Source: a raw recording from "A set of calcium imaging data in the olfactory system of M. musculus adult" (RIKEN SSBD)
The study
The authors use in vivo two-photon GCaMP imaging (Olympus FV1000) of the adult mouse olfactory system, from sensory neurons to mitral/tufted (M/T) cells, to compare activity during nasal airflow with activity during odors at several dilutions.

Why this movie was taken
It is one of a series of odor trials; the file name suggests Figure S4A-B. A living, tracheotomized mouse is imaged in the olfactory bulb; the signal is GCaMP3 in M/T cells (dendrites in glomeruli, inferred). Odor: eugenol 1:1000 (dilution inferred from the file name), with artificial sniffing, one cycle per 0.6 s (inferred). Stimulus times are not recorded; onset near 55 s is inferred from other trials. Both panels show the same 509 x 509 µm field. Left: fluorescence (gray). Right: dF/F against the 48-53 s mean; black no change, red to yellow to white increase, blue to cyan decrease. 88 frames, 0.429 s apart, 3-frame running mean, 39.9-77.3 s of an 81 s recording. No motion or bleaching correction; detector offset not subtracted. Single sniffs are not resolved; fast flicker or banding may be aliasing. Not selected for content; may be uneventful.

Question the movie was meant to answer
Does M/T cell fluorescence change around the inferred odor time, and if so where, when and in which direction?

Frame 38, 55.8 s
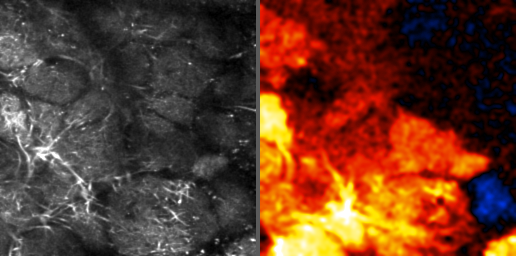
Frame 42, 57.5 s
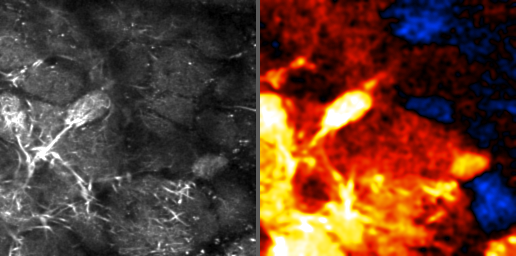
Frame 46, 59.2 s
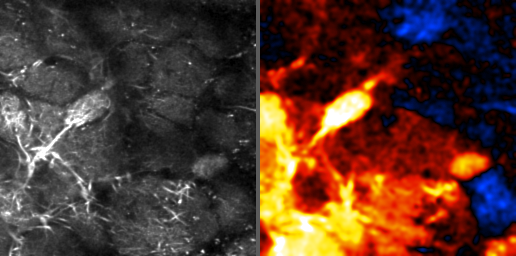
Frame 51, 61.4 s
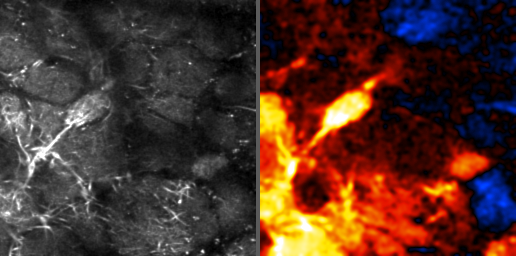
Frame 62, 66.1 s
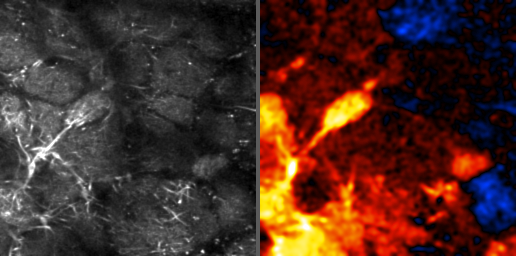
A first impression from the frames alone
One tuft starts late, rises again at apparent odor offset and decays over several seconds. Frames: this tuft is barely raised at 55.8 s and strong by 56.7-57.5 s, about 0.75 s behind the edge glomerulus on similar scan lines (notes). It sags to about 74% above baseline, turns up to about 90% at 68.3 s while the edge and small isolated glomeruli collapse, and reaches baseline only near 76 s. Knowledge: the tail is much longer than GCaMP3 decay after brief firing. Inference: one mechanism could explain all three features, namely early inhibition that delays onset, limits the plateau and lifts at offset. Slow sensory recruitment plus lingering odor would explain the delay and tail, but not easily the second rise.

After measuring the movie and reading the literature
Slow-starting dendrite tuft rebounds when odor stops
In one mouse's olfactory bulb, one small bundle of nerve-cell branches out of 12 responding regions started its response to eugenol nearly a second late, brightened again as others switched off and faded over several seconds, in all three repeats examined, though the cause was not tested.

The tests that would locate the cause, sensory-terminal or glutamate imaging of this tuft, a concentration series, and a GABA blocker, cannot be run on these movies. What follows is a description of one tuft in one field, with mechanism inferred.

Most glomeruli brighten together near 55.5 s and collapse near 67.4 s; some darken during odor and recover then. One small oval tuft differs. In 3 of 3 trials it reaches half its peak 0.78-0.82 s after the edge glomerulus, corrected for scan row; 1 of 12 responding ROIs lags by more than 0.5 s. As neighbours shut off it brightens again, by 0.25, 0.10 and 0.34, above the largest equal-length plateau fluctuation in each trial (0.02, 0.02, 0.06). In Eugenol_8 a fixed window gives 0.00, and 0.10 only narrowly passes the pre-odor maximum of 0.08, so that trial is weak. The rise fills the tuft and runs along its process while surrounding tissue darkens. It then fades with time constant 2.1-2.7 s; 2 of 12 ROIs have such a tail, while others with the same indicator fall below baseline within about a second.

Processing does not explain it. Averaging a monotone decay over three frames makes no second rise, all ROIs share the averaging, and baseline choice cannot shift half-rise by 0.8 s. Motion, saturation, scan row and neuropil were checked. Gray amplitudes are inflated by the display floor.

The single cause proposed by the first reader, early inhibition, is weaker. Timing at offset fits release of suppressed glomeruli. But there is no early dip, the bottom-left glomerulus has the tail without the lag, 4 of 6 non-responding ROIs have the offset step without a large onset response, and lag and step are not positively related over the field. I favour separate slow drive and offset release (about 50%). Against even this, lag and tail come apart in the bottom-left glomerulus, and the tuft's stem decays faster than the tuft. Lower sniff-alias modulation suggests tonic drive but could reflect size or kinetics. A wholly sensory origin, with relief from saturation as odor clears, remains at about 33%.

The nearest paper opened (PMC8059884) already has slow glutamate rises and slow returns after odor, with M/T calcium following. Mitral off-responses during long odors are known too. What remains is the combination in one tuft. The source paper could not be read. It is a reliable new case of a known kind.

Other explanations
(1) First reader's single cause, early inhibition that delays, limits and lifts: about 12%. For: offset timing. Against: no early dip (tuft +5% and +14% at 54.9 and 55.4 s while a suppressed glomerulus is -8% and -13%; ring-subtracted values also positive); tail and offset step each occur without the lag elsewhere. A shunting inhibition without a dip is not excluded.
(2) Wholly sensory or upstream: slow receptor recruitment, slow clearance, and relief from saturation, block or antagonism as concentration falls, including an airflow change at the valve: about 33%. For: glutamate input and M/T calcium closely agree in published work. Against: a high-affinity receptor would usually respond early. Untested.
(3) Separate ON and OFF sister cells: about 3%; step and onset pixels match (r=0.74).
(4) Artefact: about 2%. Motion, scan row, running mean, saturation and neuropil were checked.

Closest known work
Nearest opened: PMC8059884 (Moran 2021; passages). Glutamate onto M/T dendrites includes slow facilitating rises and prolonged increases that return slowly after odor; glutamate and M/T calcium patterns agree within a glomerulus (r=0.87 anesthetized). Same: slow onset and slow tail at glomerular level. Differs: no second rise at offset on top of an ON response in the passages read; other odors, shorter stimuli. Left as new: the combination in one M/T tuft, with the offset rise traced along its process.
PMC4219419 (passages): 15 s odors; mitral cells with slow rise, slow decay and occasional off-responses, none in almost 1000 tufted cell-odor pairs. Somata, not one tuft.
PMC3578271 (passages): juxtaglomerular OFF cells and rebound after inhibition. Different cells.
PMC6768483 (passages): post-odor sensory responses in the lateral bulb, mainly at low concentration, with pressure confound; not seen in the dorsal bulb.
PMC8578712 (passages): GABA-B block changes the gain, not the inhalation-linked timing, of glutamate input.
PMC3610170 (passages): apparent offset responses from sniff bursts in awake mice.
PMC6597857 (passages): M/T latencies more delayed and diverse than sensory input.

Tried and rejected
Undoing the 3-frame mean keeps the lag but is too noisy to time the offset minimum. Scan-row correction does not remove the lag. Simulating a monotone decay through the 3-frame mean gives no upward step (largest change -0.005). Ring subtraction does not remove the rise or uncover an early dip. Field-wide pixel correlations: lag-step rho -0.24, lag-tail 0.37, step-tail 0.31; pixels are not independent, so P values are not used; lag-step is opposite to a shared-cause prediction. A single-pixel step over 67.8-69.1 s gave only 0.03, since the window includes decay. The fixed-window step in Eugenol_8 is 0.00. Sister-cell OFF map rejected. One literature search was refused because the allowance was spent, so the print search is limited. Hand-placed ROIs are not a full census of glomeruli.

